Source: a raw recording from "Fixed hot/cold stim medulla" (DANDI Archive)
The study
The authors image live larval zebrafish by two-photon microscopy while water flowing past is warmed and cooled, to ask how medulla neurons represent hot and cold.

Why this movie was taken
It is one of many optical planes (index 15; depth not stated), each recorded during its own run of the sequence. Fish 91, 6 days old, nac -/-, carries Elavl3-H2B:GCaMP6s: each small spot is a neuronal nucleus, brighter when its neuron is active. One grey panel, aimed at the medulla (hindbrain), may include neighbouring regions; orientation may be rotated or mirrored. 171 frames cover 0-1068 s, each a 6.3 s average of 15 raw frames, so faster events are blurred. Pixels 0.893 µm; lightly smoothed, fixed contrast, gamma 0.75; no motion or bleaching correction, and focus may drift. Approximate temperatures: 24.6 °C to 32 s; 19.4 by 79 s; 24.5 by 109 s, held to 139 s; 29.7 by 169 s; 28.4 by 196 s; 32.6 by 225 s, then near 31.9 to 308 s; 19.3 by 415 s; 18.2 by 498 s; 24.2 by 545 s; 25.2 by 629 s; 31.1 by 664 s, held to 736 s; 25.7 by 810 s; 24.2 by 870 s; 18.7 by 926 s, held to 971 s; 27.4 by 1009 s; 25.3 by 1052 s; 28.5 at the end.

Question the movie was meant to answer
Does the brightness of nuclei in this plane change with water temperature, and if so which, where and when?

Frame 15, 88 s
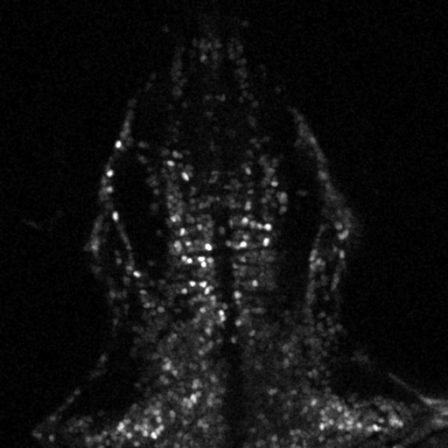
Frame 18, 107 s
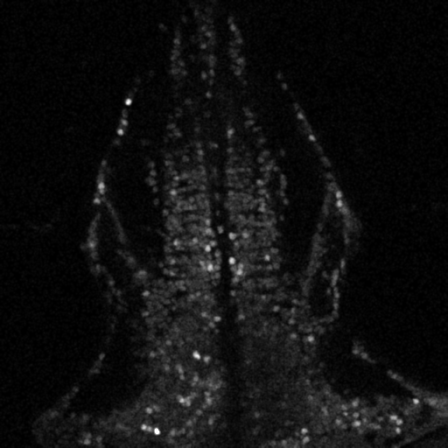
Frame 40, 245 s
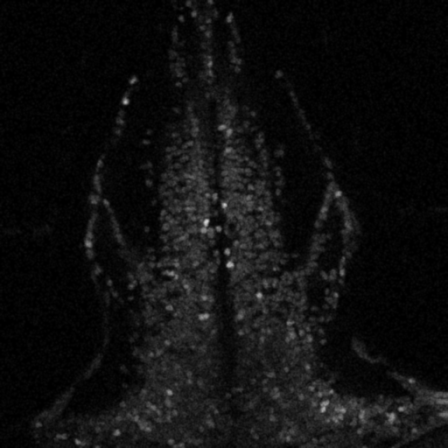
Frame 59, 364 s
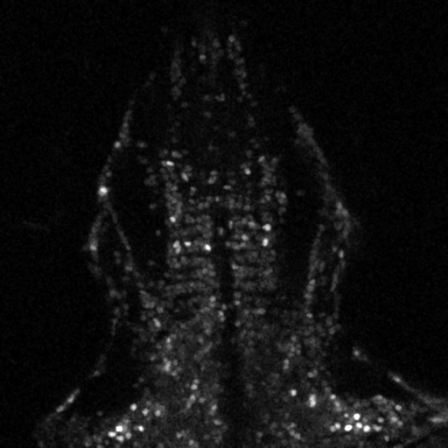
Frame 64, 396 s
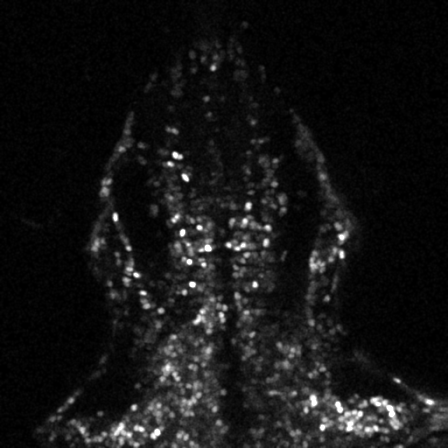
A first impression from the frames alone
A mirror-symmetric neuron pair is lit during or just after each cooling, but not at similar depth near 25 °C. Seen: nuclei about equally far from the midline are bright at 396-427 s, and similarly placed ones are lit, less strongly, at 88 and 911 s. They are not bright at 823 s, when rows and midline look close to the 390-427 s plane. Both fade by about 440 s while the water stays cold. Inference: they may be a bilateral homologous cell type that responds late in cooling and adapts, which is more specific than a general cold rise. Drift and waning swim drive could contribute to the fading.

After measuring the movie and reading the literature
Two opposite hindbrain nuclei light during each cooling
In one young zebrafish, two nuclei at roughly opposite places in the hindbrain brightened in all three coolings to about 19 °C and were dim at 25 °C in matched focus, but many neighbours did the same, and nothing shows that the two form a special pair.

Tests that came out against the special claim, or could not be run, come first. Mirroring was at chance: 8 matches among 74 repeatedly cold-active cells, with up to 8 after sliding one side along the axis. The test finds 15 planted pairs every time and 9 usually, but not 4 reliably, so a single true pair remains possible but unsupported. The pair could not be sought in another fish or movie, because none of the 5 opened shares its depth. Atlas position, tail movement and other ramp rates were unavailable.

What is seen is simple. Two hindbrain nuclei on opposite sides brighten in 3 of 3 coolings to about 19 °C, at the same places to about a pixel. The tissue moves through focus as temperature changes (frames 30 and 66 share almost no structure, r = 0.07), so I compared frames whose quiet neighbours look alike. Near 25 °C the pair reads about 5 and 4; in matched cold frames, 77-82 and 54-57. A second measure gives 12.6-fold and 14.0-fold. Cells merely entering the plane would not do this.

They are not unusual: 15 of 68 nuclei in the strip are at least threefold brighter in every cooling, 10 of them clearly on the left. Nor are they late: they reach half brightness within each ramp, mid-range among 43 bright neighbours. They also differ from each other. The left leads by two frames in the slow cooling and alone shows bumps at frames 88-90 (while warming from the cold) and 130. The first of these goes against a purely cooling-driven left cell, although focus has shifted there.

The fade in sustained cold is ambiguous. Both cells are dimmer when fading than when rising at roughly equal focus, which favours adaptation. But focus is lost at the same time, and across the 5 other movies cold cells fall least where focus is steadiest (33.8 to 28.7) and most where it drifts (47.7 to 13.5). Adaptation is not shown.

Could processing have produced the pattern? Averaging 15 frames blurs events under about 6 s and blurs motion, as at frames 159-160, but cannot create rises of many frames at fixed places. The ceiling clips cooling 2, so its peak size is a lower limit. Single-plane excerpting does confound fading and onset order with depth.

The nearest paper opened, PMC10310322, describes a cluster excited by colder temperatures, mainly in hind- and midbrain. Left as new are two individual examples in one fish. Cause and cell type are untested.

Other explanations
1. Pure focus artefact: under 5%. Focus-matched contrast is above tenfold.
2. True homologous pair: about 10%. For: similar position, L-R r = 0.91 over the frames used. Against: chance-level mirroring, 15 of 68 alike and mostly on the left, a two-frame left lead in cooling 2, and left-only bumps at frames 88-90 and 130.
3. Adaptation adds to the fade: about 35%. For: at rough focus match of about 0.53, L is 46-58 rising (frames 145, 12) and 27-34 fading (74, 154); R is 49-59 rising and 17-25 fading. Against: focus drifts at the same time. Cold-cell medians from cooling 2 to its hold fall in every other movie, least where focus is steadiest: plane 0, 33.8 to 28.7 (frame 78 match 0.71); fish 89, 40.4 to 26.4 (0.69); plane 6, 48.5 to 19.0 (0.55); plane 9, 44.1 to 12.8 (0.51); fish 95, 47.7 to 13.5 (0.34). Mixed: focus loss explains much, not provably all.
4. Swim or arousal drive: about 20-25% as a contributor; no tail record, so untested.
5. Temperature acting on the indicator itself: under 5%; most strip nuclei do not rise threefold (53 of 68).

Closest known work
Nearest: PMC10310322 (MINE, eLife 2023; opened in part). Same: larval zebrafish, slow nuclear calcium indicator, temperature stimulus; its cluster 12 is excited by colder temperatures and found predominantly in hind- and midbrain. Differs: 10 s stimulus histories, population clusters, no individual left-right pair described in the passages read. Left as new: only two individual examples in one fish, with focus-matched values.
PMC12151342 (2025; keyword search only): temperature stimuli with swim feedback; no passage on hindbrain or medulla cold cells came up.
Haesemeyer et al. 2018 is cited in PMC10310322 and was not opened.

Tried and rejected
- Isomap depth coordinate: coarse and influenced by active cells; replaced with masked local matching.
- Chained registration: accumulates error; direct matching used.
- Local mirror test with fixed midline: 6 matches at a 4 px offset against about 2 elsewhere; not borne out by the tilt-fitted test.
- Mirror test in a check searched more midlines for the real data than for the null, which favours finding mirroring; none was found. A check equalised the searches and added planted pairs; that validation was done in the main movie only.
- Not possible here: same pair at matched depth in another movie or fish, atlas registration, tail movement, ramps of other rates.

